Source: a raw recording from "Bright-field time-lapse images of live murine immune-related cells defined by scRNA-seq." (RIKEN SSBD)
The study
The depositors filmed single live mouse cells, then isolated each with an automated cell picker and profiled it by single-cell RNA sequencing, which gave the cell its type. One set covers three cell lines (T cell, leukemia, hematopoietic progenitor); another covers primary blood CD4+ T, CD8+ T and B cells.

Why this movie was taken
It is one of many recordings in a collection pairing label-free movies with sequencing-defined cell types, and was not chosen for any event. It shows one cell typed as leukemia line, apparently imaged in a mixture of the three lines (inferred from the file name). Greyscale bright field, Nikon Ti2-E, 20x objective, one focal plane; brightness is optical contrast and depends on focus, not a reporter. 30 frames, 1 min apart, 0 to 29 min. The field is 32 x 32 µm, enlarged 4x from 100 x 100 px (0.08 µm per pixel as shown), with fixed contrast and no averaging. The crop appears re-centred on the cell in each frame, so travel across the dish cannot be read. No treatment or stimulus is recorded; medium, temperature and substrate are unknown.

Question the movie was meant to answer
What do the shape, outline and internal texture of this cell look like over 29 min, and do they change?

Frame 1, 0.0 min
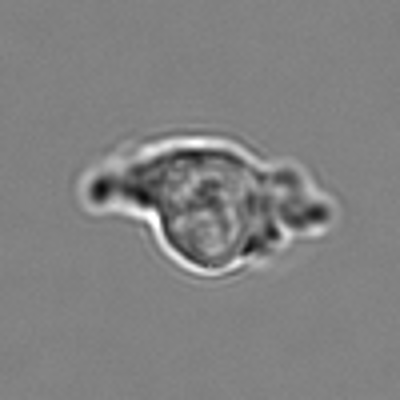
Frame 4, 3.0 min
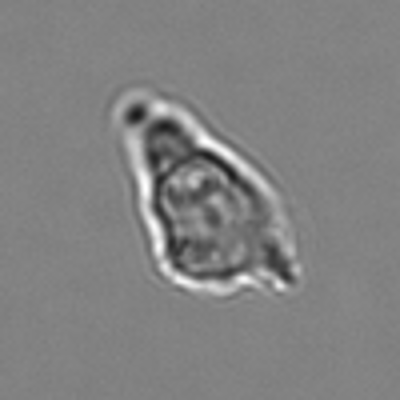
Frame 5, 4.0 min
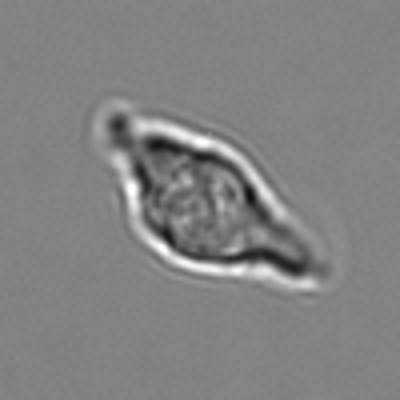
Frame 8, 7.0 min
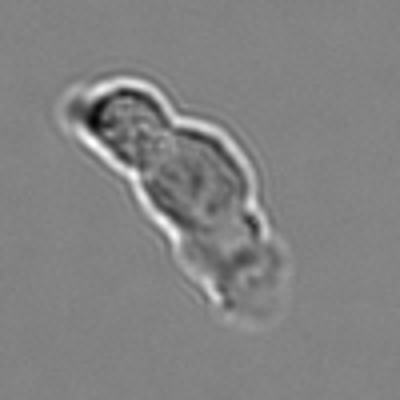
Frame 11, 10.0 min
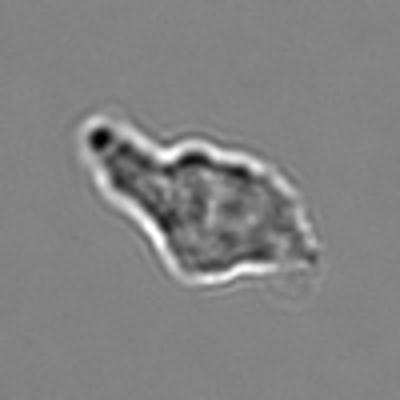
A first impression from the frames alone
Polarity direction survives rounding, pinching and repeated loss of the front. Seen: the knob or narrow end stays on broadly the same side of the cell for 26 min, although the cell becomes nearly round at 16 min, splits into sphere and lobe at 18 min, and loses or reshapes its front many times. At 16 min the ragged fringe lies toward the former rear, and the knob is back on that side by 19 min. Inference: a rear-based memory (tail cortex, microtubule-organising centre, organelle cluster) may outlast the front and set the next run. An outside bias such as flow, tilt or a gradient could give the same persistence.

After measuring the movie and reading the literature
Leukemia cell's tail side returns after rounding up
By eye, one crawling mouse leukemia cell kept its tail-like knob on about the same side for most of 25 minutes and got it back there after briefly rounding up once, but automatic measures did not confirm this firmly and a memory inside the cell cannot be told from an outside pull or an anchoring thread.

What fails comes first. Four automatic rules for finding the rear (darker, narrower, smoother or brighter-halo tip) give R of 0.07-0.36 over t0-26 and do not confirm a constant rear. The claim rests on one unblinded reading by eye. Travel and neighbour headings, which would settle the direction of polarity and any shared bias, cannot be read from re-centred crops.

By eye, the first reader's description holds for most of the movie. The knob or narrow tail is at 145 deg (upper left) in 13 of 13 frames to t12, and at 136 deg in 7 of 7 frames from t18 to t24. Between them the cell shortens to an aspect ratio of 1.12 at t16, then shows a sphere with a dark lobe at t18, the lobe at upper left. But the rear could be assigned in only 2 of the 5 frames t13-17, a spike points down or lower left at t14 and t17, and by t27-29 the tail is about 85 deg away. It is one rounding event, and a random new rear would fall within 20 deg of the old one 1 time in 9.

Across movies, 2 of 3 testable leukemia cells regain the tail side, with one event each. In plate13_76 the knob is lost at t15-17 and returns at 118-133 deg, against 116 deg before, though it swings to 61-92 deg soon after. In plate16_26 the mean protrusion direction moves from -70 to -169 deg and scatters (R 0.39). Three further cells are too round to test.

The cause is untested. A slowly dissolving uropod-like tail is my preferred account (about 45%). Outside bias (20%) is suggested by three leukemia cells pointing to the image's upper left, but a fourth does not, and 3 of 4 within 34 deg has a chance of 0.093. Anchoring (20%) fits plate13_76, where a thin filament stays visible at t15-18, but no filament is detected in the main cell, and in plate16_26 one persists while protrusions change side. Annotation bias or chance return keeps 15%. Splicing or averaging did not produce it: frames all differ and re-centring does not rotate.

The record says nothing on polarity. The nearest paper I opened, PMC8595366, shows HL60 rears resisting new signals and some cells reverting to their first direction; PMC7010256 reports spherical CLL cells with polarised markers. What remains new is an unlabelled example in two mouse leukemia cells. That is a modest lead, and the filaments are a caution when reading polarity in this collection.

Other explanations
1. Outside bias (flow, tilt, convection, stage motion), about 20%. For: main rear about 141 deg, plate13_76 knob 111-116 deg and plate16_26 filament 123 deg lie within an arc of 34 deg. Against: the fourth leukemia cell, plate9_76, has its granular cap at right then top and a protrusion at left, so it is 3 of 4, and chance of at least 3 of 4 in 34 deg is 0.093 (the 0.027 of a check ignored that cell). Post hoc. The main cell's late turn also speaks against it. Neighbour headings unavailable.
2. Tail anchored by a filament or retraction fibre, about 20%. For: in plate13_76 a filament near 132 deg is visible at t15-18 while the knob is lost and regained (scores 5.6-10.5, main maximum 4.7). Against: none detected in the main movie; in plate16_26 the filament stays (mean 123 deg, R 0.98) while protrusions change side; the detector also scores debris in plate13_76 (60.5 in frame 12), and round control cells reach 7.9 in its second version.
3. Annotation bias or slow drift with chance return, about 15%. A random new rear falls within 20 deg of the old one 1 time in 9, so one event is weak evidence; four automatic rules failed.
4. Crop or splice artefact, under 2%.

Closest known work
Nearest opened: PMC8595366 (passages). HL60 cells in channels; a strong rear is refractory to receptor input through RhoA/myosin II, and some cells flip transiently and revert. Same: the rear outlasts a disturbed front in leukemia-derived cells. Differs: confinement and optogenetic stimulus; the passages read do not describe rounding. It credits directional memory to Prentice-Mott 2016 PNAS, not opened. 
PMC7010256 (passages): some spherical CLL cells keep CD50/CXCR4 polarised. Differs: imaging flow cytometry snapshots of human primary cells. 
PMC2808253 (passages): microtubules needed for a stable uropod in a T line; long tails stay attached under ROCK inhibitor. 
PMC10651737 (passages): uropod as wind vane under flow. 
PMC8230032 (passages): tethers behind rolling neutrophils under shear. PMC4928115: abstract only. 
Left as new: only an unlabelled example, through one near-round episode in each of 2 mouse leukemia cells with no recorded stimulus.

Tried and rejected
Skew along the long axis: near zero in most frames, uninformative. Darker, narrower, smoother and brighter-halo tip rules: R 0.07-0.36, none confirms the claim. Upper-left line score: lifts round controls too. Lobe splitting: worked in frame 21 only. Travel from off-centre crops: rejected. The 0.027 three-movie figure: replaced by 0.093 after counting plate9_76. Frames t25-26: not counted, no knob visible. Corrected from the first draft: 21 assignable one-minute pairs, not 29; plate13_76 has no assigned knob from t15, not t16. Two of the seven listed movies were not opened (limit of five).

